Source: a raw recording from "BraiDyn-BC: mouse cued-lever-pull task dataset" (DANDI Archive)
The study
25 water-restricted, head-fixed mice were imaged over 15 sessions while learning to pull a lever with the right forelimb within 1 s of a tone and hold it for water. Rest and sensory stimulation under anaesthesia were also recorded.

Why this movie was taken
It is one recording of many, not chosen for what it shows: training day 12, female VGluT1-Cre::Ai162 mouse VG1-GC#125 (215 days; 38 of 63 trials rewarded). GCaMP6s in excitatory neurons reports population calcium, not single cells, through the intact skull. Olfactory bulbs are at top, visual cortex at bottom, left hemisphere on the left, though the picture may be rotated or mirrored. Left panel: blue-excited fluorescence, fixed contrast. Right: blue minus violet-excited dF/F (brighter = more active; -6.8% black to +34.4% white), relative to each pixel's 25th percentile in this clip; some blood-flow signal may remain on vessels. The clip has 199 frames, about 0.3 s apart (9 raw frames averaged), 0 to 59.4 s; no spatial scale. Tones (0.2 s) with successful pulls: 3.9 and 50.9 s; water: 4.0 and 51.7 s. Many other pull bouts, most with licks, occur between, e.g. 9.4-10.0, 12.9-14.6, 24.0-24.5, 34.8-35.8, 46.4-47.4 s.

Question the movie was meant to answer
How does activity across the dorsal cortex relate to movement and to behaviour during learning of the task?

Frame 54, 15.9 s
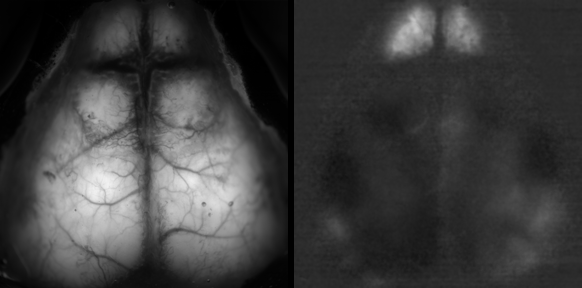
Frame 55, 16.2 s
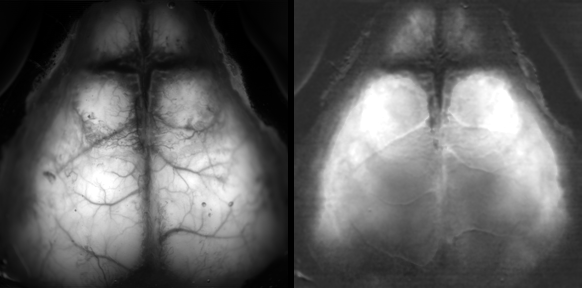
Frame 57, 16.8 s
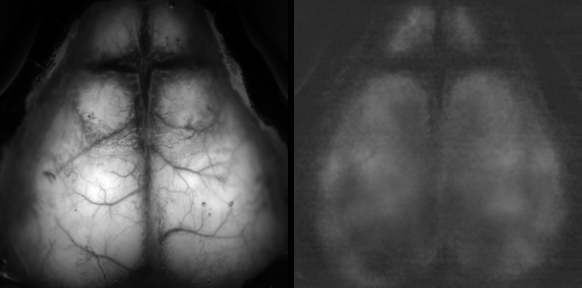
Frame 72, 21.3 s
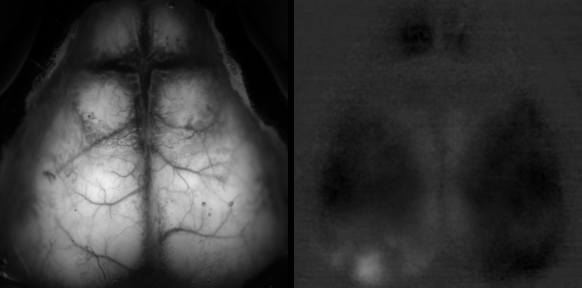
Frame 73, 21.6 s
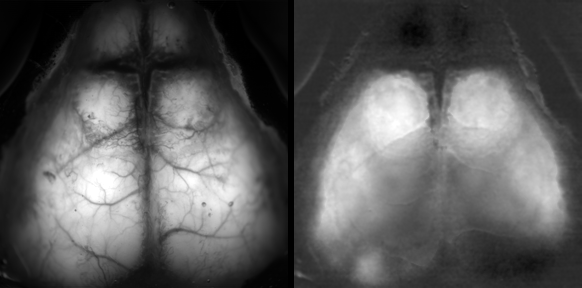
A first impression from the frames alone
A medial frontal node and a limb or trunk node seem to alternate around actions. At 11.7 and 23.7 s, before pulls, medial frontal cortex is raised while a compact limb or trunk pocket is low. During or after pulling (13.5, 35.4, 40.5, 47.4, 52.5 and 55.8 s) the pattern inverts: the limb or trunk zone is active and a rounded medial frontal zone is a local hole although more lateral frontal cortex is often active. The notes describe the limb pocket but not this frontal hole. The sign change makes a fixed optical shadow unlikely. Possible causes are a preparatory medial frontal population that is released when movement begins, or competition between planning and feedback states. Large surges activate both zones, so the opposition depends on state.

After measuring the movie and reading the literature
Frontal burst ends early; limb cortex stays active
In this mouse, around each lever pull the medial frontal cortex brightens briefly and fades while limb sensory cortex usually stays bright for about as long as the pull lasts, so the two look like they alternate although across pulls they tend to be strong or weak together.

The first reader saw medial frontal cortex and a limb or trunk zone taking turns around lever pulls. Limits first: no causal test, full-rate frames or body video were available, so cause is untested, and the clearest parts come from one mouse on two days.

The picture is real in the named frames. Aligned to 16 pulls, the medial frontal signal falls from 11.4 to 1.1% within 1.2 s while the limb zone is still at 8.6%. Limb outlasts medial frontal activity in 14 of 16 bouts, and in 10 of 11 in the same mouse two training days earlier. Limb duration follows pull duration (Spearman 0.92); medial frontal duration does not (-0.28). At a surge without a pull, limb cortex falls as quickly as frontal cortex. In the two other mice this dissociation is not reliable (4/11, 11/19, 2/4), and there frontal duration also follows the pull. Nor is a frontal-first order secure: the limb peak is later in 10 of 16, equal in 5, earlier in 1.

The hole is mainly a zone with less signal than lateral frontal cortex that has already come down; it falls under its own lowest quarter in only 2 of 16 bouts. Blue fluorescence alone shows it, so a vessel shadow is unlikely.

Competition is not supported. Across bouts the two zones vary together in all five clips with pulls (0.37 to 0.93; two significant), and they correlate positively in raw traces (+0.43) and at rest (+0.64). The negative value (-0.78) comes after regressing out the brain mean and flips with another regressor. Against my reading, it is extreme among random pairs (lowest 0.7%), and event-locked inhibition riding on a common drive is not excluded.

The pre-pull half is a relative state. Medial frontal exceeds limb cortex before 9 of 11 isolated pulls here and 7 of 9 on the other day, but 3/7, 5/8 and 1/4 in other mice. It arises because limb cortex is very low; medial frontal cortex is itself below its average. Frames 40 and 80 show a midline band including posterior midline. Per-pixel baselines influence the sign elsewhere, though not here. Published lever-pull imaging found low motor cortex before pulls and warned that recent pulls impose such oscillations (PMC9671502).

The source paper already states that secondary motor cortex quickly recovers while primary motor and limb somatosensory cortex stay slightly above baseline after reward (PMC12307678); captions suggest that it plots this. What is left as new, the pre-pull midline state and limb duration tracking, is weak evidence from one mouse.

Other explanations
1. Preparatory medial frontal state released at movement (about 10%). For: MF over LIMB before isolated pulls in 9/11 and, on day 10, 7/9 bouts. Against: MF itself is low then, LIMB lower; not reliable in two other mice; the raised zone in frames 40 and 80 is a whole-midline band.
2. Active competition (about 7%). For: partial r -0.78; raw r -0.50 between LIMB and MF 0.9 s later. Against: LF gives nearly the same lag value (-0.46) and the brain mean is itself negatively autocorrelated (-0.17 at 0.9 s, -0.35 at 1.5 s) because bouts recur; across-bout and rest correlations are positive. Event-locked inhibition that scales with a common drive is not excluded.
3. Global-mean removal. It makes the strong negative correlation (sign flips with the regressor) but not the visible spatial pattern.
4. Vessel or blood-flow artefact (about 3%). Against: blue alone shows it. The blue trace is not free of absorption changes.
5. Midline network against lateral cortex between bouts (about 15% for frames 40 and 80 only; compatible with the main account). For: MF-RSC partial +0.26, RSC-LIMB -0.40. Against: rest clip MF-RSC partial -0.63.

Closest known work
PMC12307678 (opened, passages): same data set, faster return of secondary motor than of primary motor and limb somatosensory cortex. Left over: a local medial frontal hole, limb duration tracking the pull, and the relative pre-pull midline state, all from one mouse.
PMC9671502 (opened, passages): self-initiated lever pulls; average motor cortex signal falls before rewarded pulls, limb somatosensory cortex was generally most informative for upcoming pulls, and oscillations are likely enforced by repeated recent pulls. Same: low limb phase before pulls. Differs: uncued, 15 s lockout, no medial frontal versus limb comparison in the passages read.
PMC10120783 (opened, passages): locomotion; start activations diminish in steady walking, when S1 nodes are largest. Same order, other action.
PMC8285666 (abstract only): sensory-cued delayed licking, enhanced secondary motor with reduced orofacial cortex.
PMC13738511 (opened, abstract only available): rest-derived rotational mode predicts lever pulling; a related sequence could be inside, not checkable.

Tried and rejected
Raw, partial and lagged correlations; local contrasts without the global mean (MF-LF against LIMB-VIS -0.26, against LIMB-LAT -0.05); ROI-pair nulls; event kernels (dropped as evidence against competition because it is circular); circular-shift null (bouts are quasi-periodic, so p values are approximate); isolated bouts, three duration thresholds, four baselines. First duration test used a fixed 6% threshold (LIMB 0.85, MF -0.23, n=14) and left out the 20.1 and 21.6 s bouts; replaced by a check.
Could processing make it? Averaging 9 frames blurs order below 0.3 s. Per-pixel 25th-percentile baselines shift the zero of MF-LIMB: pre-pull sign in other mice and post-pull sign on day 10 change with centring; in this clip both survive all four choices. Blue and violet were rebuilt from 8-bit gamma display. One minute was excerpted from each session. The limb ROI was moved by eye to the active zone in two other mice, so post-pull size there is partly circular.

